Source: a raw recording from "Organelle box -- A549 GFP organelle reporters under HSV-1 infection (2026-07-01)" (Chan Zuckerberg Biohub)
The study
Live A549 human lung adenocarcinoma cells, each well carrying one GFP-tagged organelle marker, are filmed uninfected or infected with mCherry-tagged herpes simplex virus 1 (HSV-1) at MOI 3. This marker has 16 infected fields (well B2) and 9 uninfected fields (well A2); fields of one well may overlap and are not independent replicates.

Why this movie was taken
It is one infected field from well B2 in a collection made to record organelle reporters with and without infection; it was not chosen for what it shows. Top left: GFP-tagged H2BC21, a chromatin marker (maximum projection, which may not span the cells' whole depth). Top right: label-free phase, one plane. Bottom left: the virus's mCherry, which fills infected cells, one plane. Bottom right: Hoechst (DNA), one plane. Spinning-disk confocal, 0.351 µm per pixel. Seven frames, at 0, 3, 6, 9, 12, 15 and 18 h after virus was added; cells can move, divide or detach unseen between frames. Fluorescence is reduced in size and shown at fixed contrast with gamma 0.7; the brightest parts can saturate. Bleaching, drift and focus are uncorrected.

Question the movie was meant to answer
Do the chromatin marker, DNA stain, cell shape and viral mCherry signal change over 18 h after virus addition, and if so when and in which cells?

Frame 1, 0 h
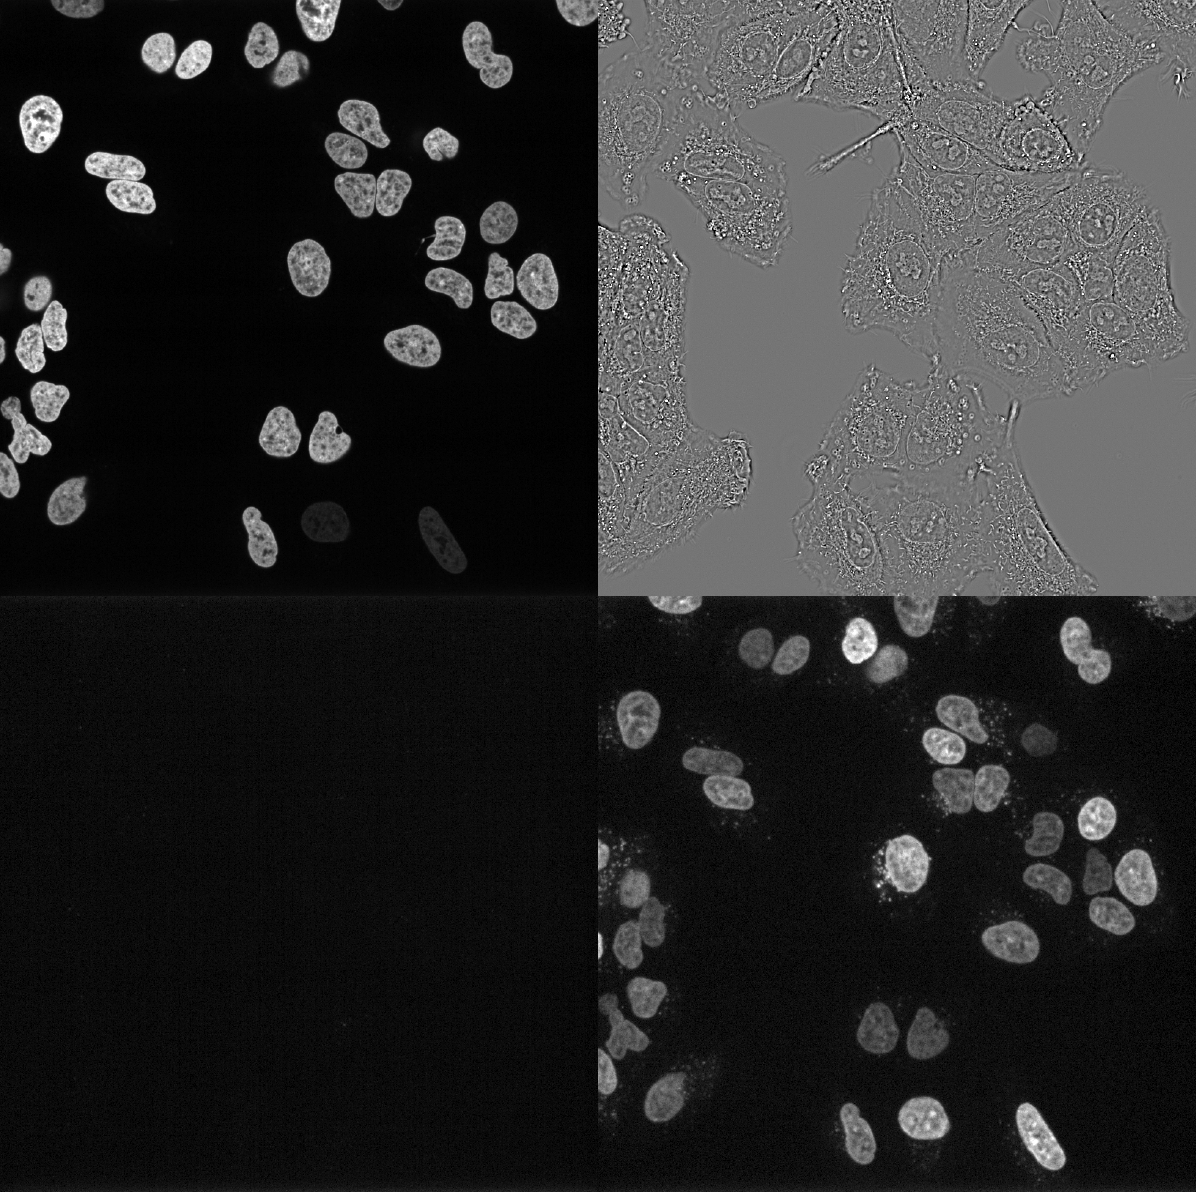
These A549 lung epithelial cells have not yet begun viral expression: at 0 h no cell shows viral mCherry above background, as expected, because an incoming genome must reach the nucleus and be transcribed before reporter protein can accumulate. The cells lie mostly flat in spread islands with thin margins and close contacts, and their nuclei and nucleoli stand out in phase.

H2BC21-GFP is built into nucleosomes, so it maps host chromatin, while Hoechst binds DNA directly. Both show interphase nuclei with a fine, mottled texture, and in the H2B signal darker holes mark nucleoli, where chromatin is sparse. I see no clear mitotic figures. Several nuclei are lobed or indented, so irregular shape is present before any infection effect. Two cells in the lower island have faint H2B but strong Hoechst, so reporter level varies between cells independently of DNA staining. Hoechst specks around some nuclei are probably dye in endosomes or mitochondrial DNA.

In other work, HSV-1 replicates its DNA in nuclear compartments that enlarge and push host chromatin toward the nuclear rim (PMC6832731), and it takes nucleoli apart (PMC13757682); infected cells also often round up. The movie tests whether, when and in which cells such changes accompany mCherry.

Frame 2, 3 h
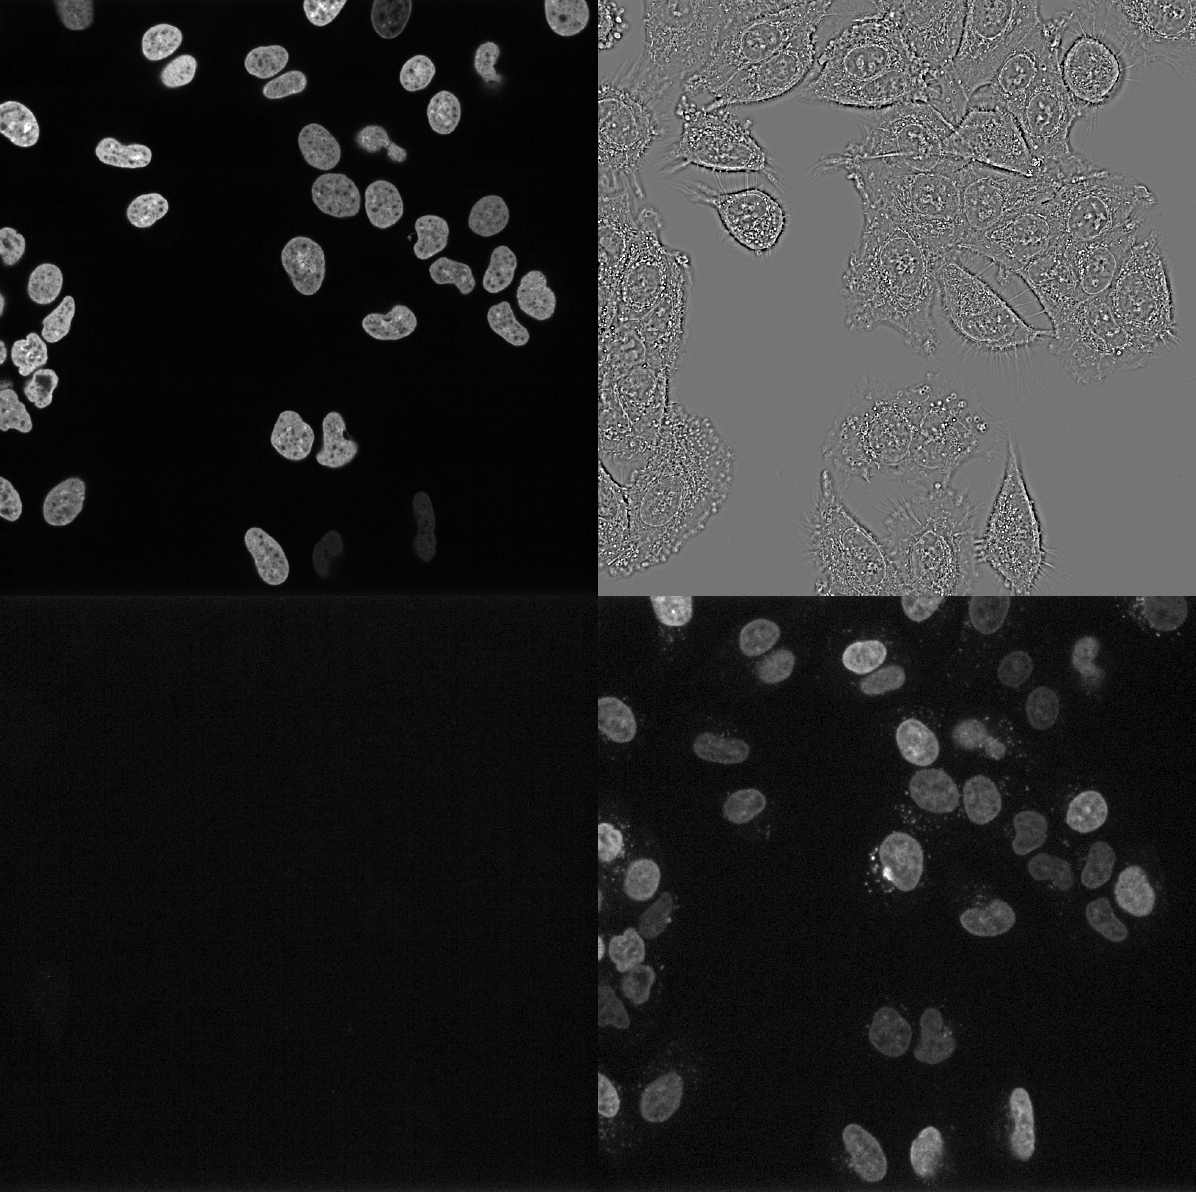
Several cells have pulled in their margins and loosened contact with neighbours while viral mCherry is still absent from nearly all of them. The pair beside the left island has separated into two compact cells, cells in the central and lower islands have become narrow or spindle-shaped, and thin fibres mark where their edges were still anchored as they withdrew. Others stay flat, so the response is uneven. Cell cover falls from about 71% to 66% of the field, whereas in two uninfected fields the cells spread further over the same 3 h. An early effect of the virus or its inoculum on adhesion is therefore likely, though different handling of the wells is not excluded.

Chromatin has also changed in many nuclei: the coarse H2B mesh with irregular gaps is now smoother and dotted with small, round dark holes, a change not evident in the uninfected fields. These may be reorganised nucleoli or other chromatin-poor bodies.

Viral expression has just begun in two cells, which are barely above background: one at the left edge and one in the left island. The left-island cell lies over a nucleus with a large central gap and H2B at its rim, a candidate for chromatin displacement but not proof of viral replication. The two H2B-faint nuclei remain faint, and have narrowed.

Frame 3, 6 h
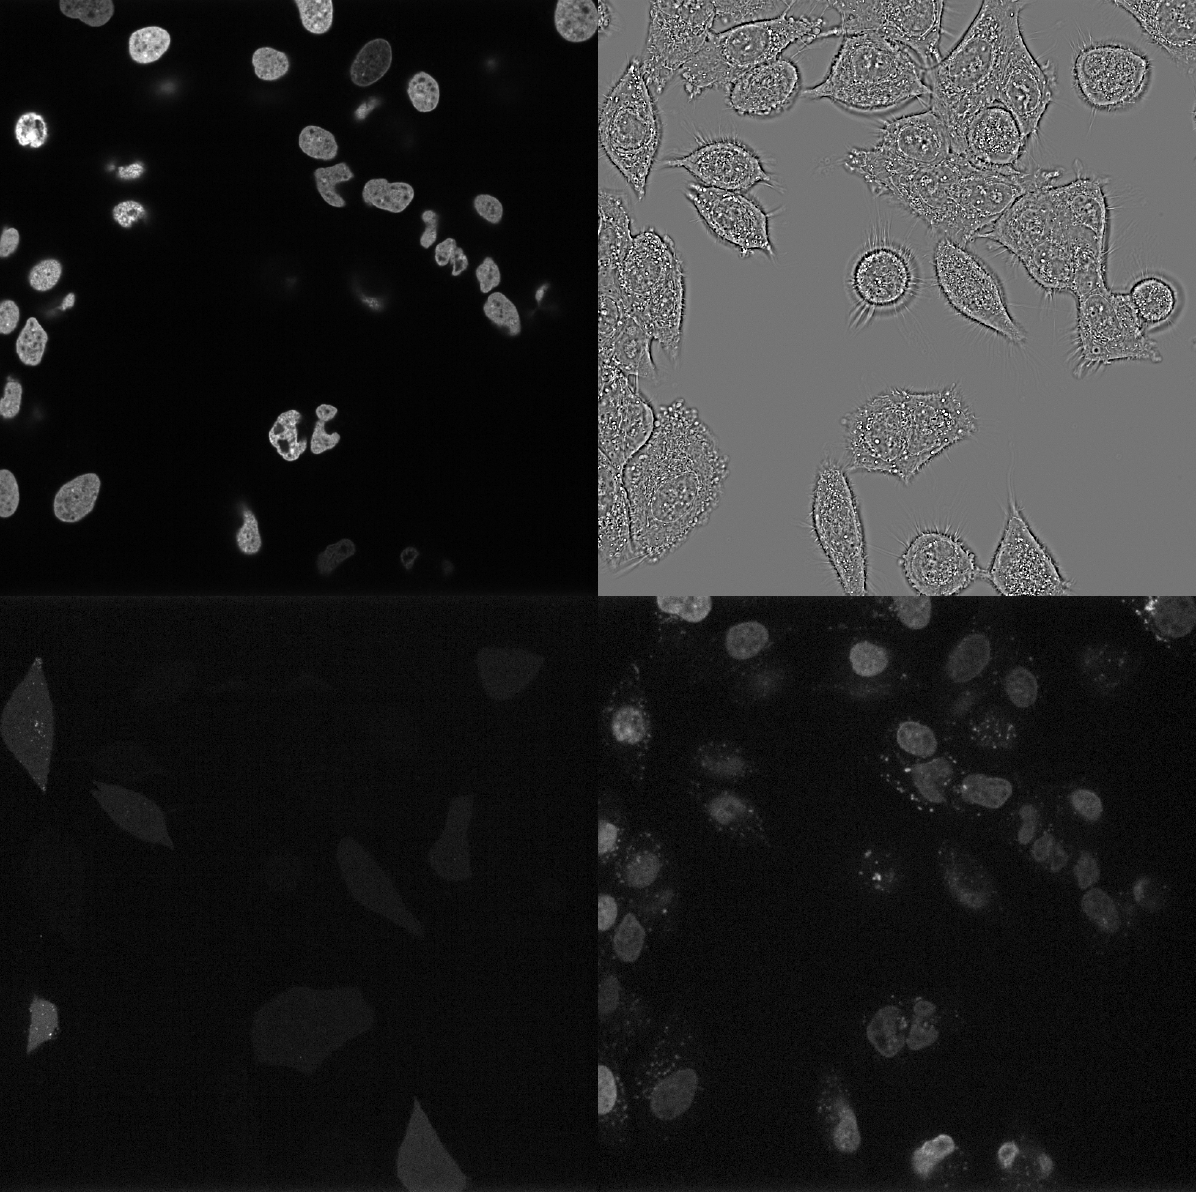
Viral gene expression has now become clear: mCherry fills about eight cells plainly and a few more faintly, and is strongest in the left-edge spindle cell and a small left-island cell, where it had just appeared at 3 h. Its uneven start probably reflects differences in genome dose or in how soon transcription began; in other work onset differed by more than 3 h between cells even at MOI 5 (PMC5671993). Cells have also contracted further, to about 57% of the field.

Chromatin reorganises most clearly in the lower island. One of two nuclei sharing an mCherry-filled outline has gone from small round holes to large voids bordered by dense H2B, while its partner is folded into lobes without comparable voids; the bright lower-right cell has a small H2B ring, matched by Hoechst. This fits viral replication compartments displacing host chromatin, though no viral DNA or protein marks those voids. In the pair beside the left island and the left-edge spindle cell, H2B is clumped into coarse, bright patches. The large flat lower-left cell, without clear mCherry, keeps a smooth nucleus.

Shape and reporter do not track strictly: the central flat cell has rounded up on retraction fibres with barely any mCherry. Its H2B has nearly vanished, as has most Hoechst, probably because its nucleus rose out of the imaged planes rather than losing histone.

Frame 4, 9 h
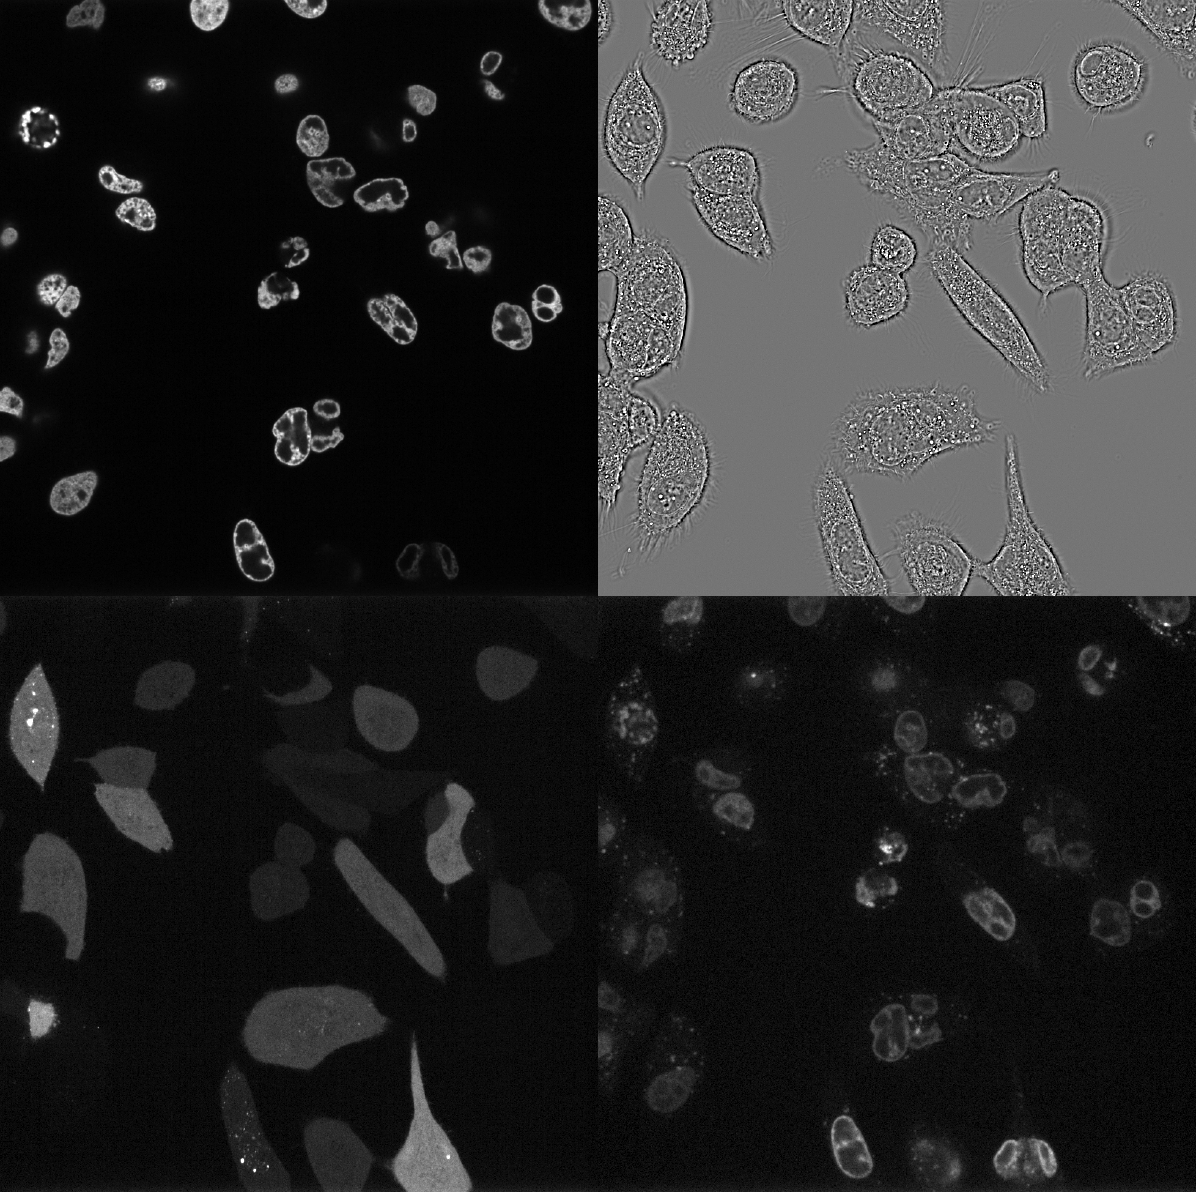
Viral expression has gone from a few early cells to most of the field: mCherry now fills about 20 cells clearly and several more dimly, and those already positive at 6 h are brighter. All cells met the virus together, so delayed expression from the first inoculum is more likely than new spread between cells, which the movie cannot exclude. The left-edge spindle cell keeps the bright mCherry spots it had at 6 h, and the lower spindle cell now has them too, possibly aggregates or vesicles.

Host chromatin is being pushed to the nuclear rim in about a third of nuclei. The lower spindle cell's nucleus, solid and mottled at 3 h and blurred at 6 h, is now a thin H2B shell crossed by strands, and Hoechst shows the same shell, so host DNA has moved along with its histones. Expanding replication compartments are the likely cause. Two central-island nuclei, and the paired shells of the round right-hand cell, are hollow although their cells' mCherry is faint, so reporter brightness does not set the nuclear stage. Conversely the large lower-left cell, narrowed and only just above background in mCherry, keeps mottled chromatin.

Two rounded, faintly positive cells now occupy the central rounded cell's place. They are equal in mCherry, and both have clumped H2B and bright Hoechst specks like those beside the central nucleus earlier, which supports division of that cell. The upper one holds less H2B, though, and no division was caught.

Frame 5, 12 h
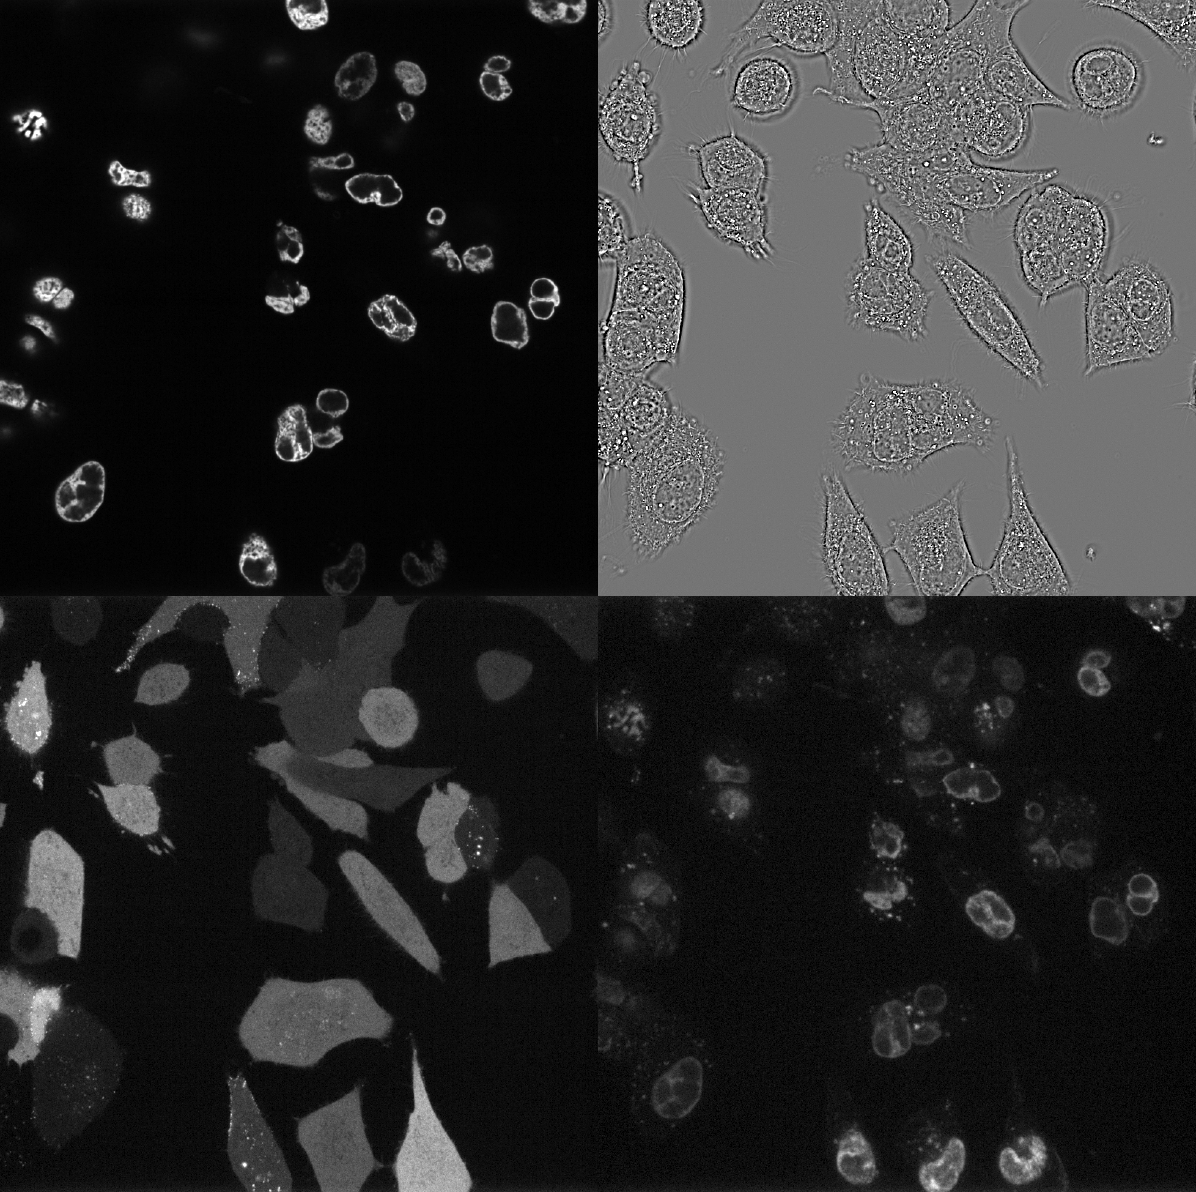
Viral reporter is now detectable in nearly every cell, including late starters. The large lower-left cell shows the nuclear change best: in 3 h its mottled nucleus has enlarged from about 215 to 315 µm² in outline and emptied to a thin H2B rim with a few inner strands, matched by Hoechst. Its mCherry, only just above background at 9 h, is now clear but less than a tenth as bright as in the brightest cells. Replication compartments probably expanded there before much reporter had accumulated.

mCherry has brightened in most cells positive at 9 h, and much of the upper island is now positive. Neighbours still differ: in the right-hand pair both nuclei are hollow, yet one cell is far brighter, again separating reporter level from nuclear stage.

In the left-edge spindle cell, the beaded H2B ring of 9 h has drawn into a few dense clumps over a smaller area as the cell shortened and its outline roughened. It keeps its mCherry, so its membrane is probably intact. The pair beside the left island has drawn in further, leaving mCherry-filled fragments at its edge.

Rounding is not one-way: the two central cells have flattened again, consistent with spreading after division, though still faint in mCherry with clumped, cavity-containing chromatin.

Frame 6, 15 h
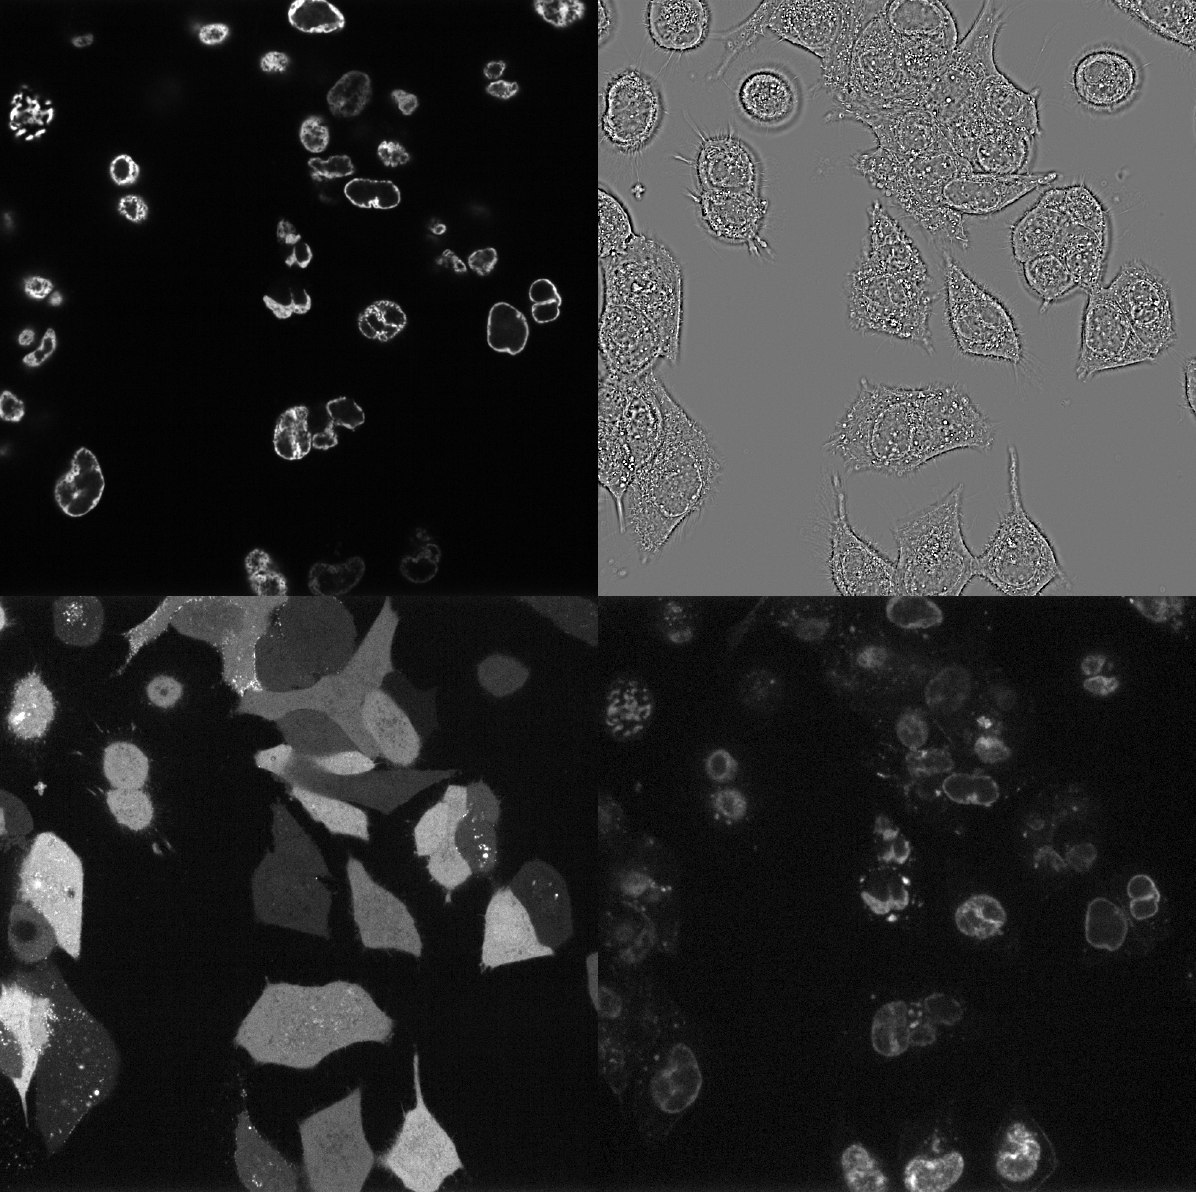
Infection is now in a late phase, in which established cells contract and intensify their reporter while their chromatin sits in shells and patches. The pair beside the left island shows this best: both cells have rounded up off their fibres, mCherry has brightened, and the coarse chromatin with small cavities seen at 12 h is now a single H2B ring around a cavity in each nucleus, matched by Hoechst. Growing or merging replication compartments probably drive the hollowing, and weakened adhesion the rounding, though rounding may also turn the nucleus in view. The central spindle and lower-right cells have shortened too.

In the left-edge cell, the few H2B clumps have spread into many patches as its nuclear area nearly doubled, from about 135 to 245 µm², so the 12 h condensation was not terminal. It keeps its mCherry.

mCherry spots have increased in the large lower-left cell and an upper-left round cell, perhaps vesicles or aggregates. The two faint central cells now form one continuous outline with several cavity-bearing chromatin pieces. Fusion is possible, but tight overlap would look similar; their even mCherry does not decide it, because the two cells have matched in brightness since 9 h.

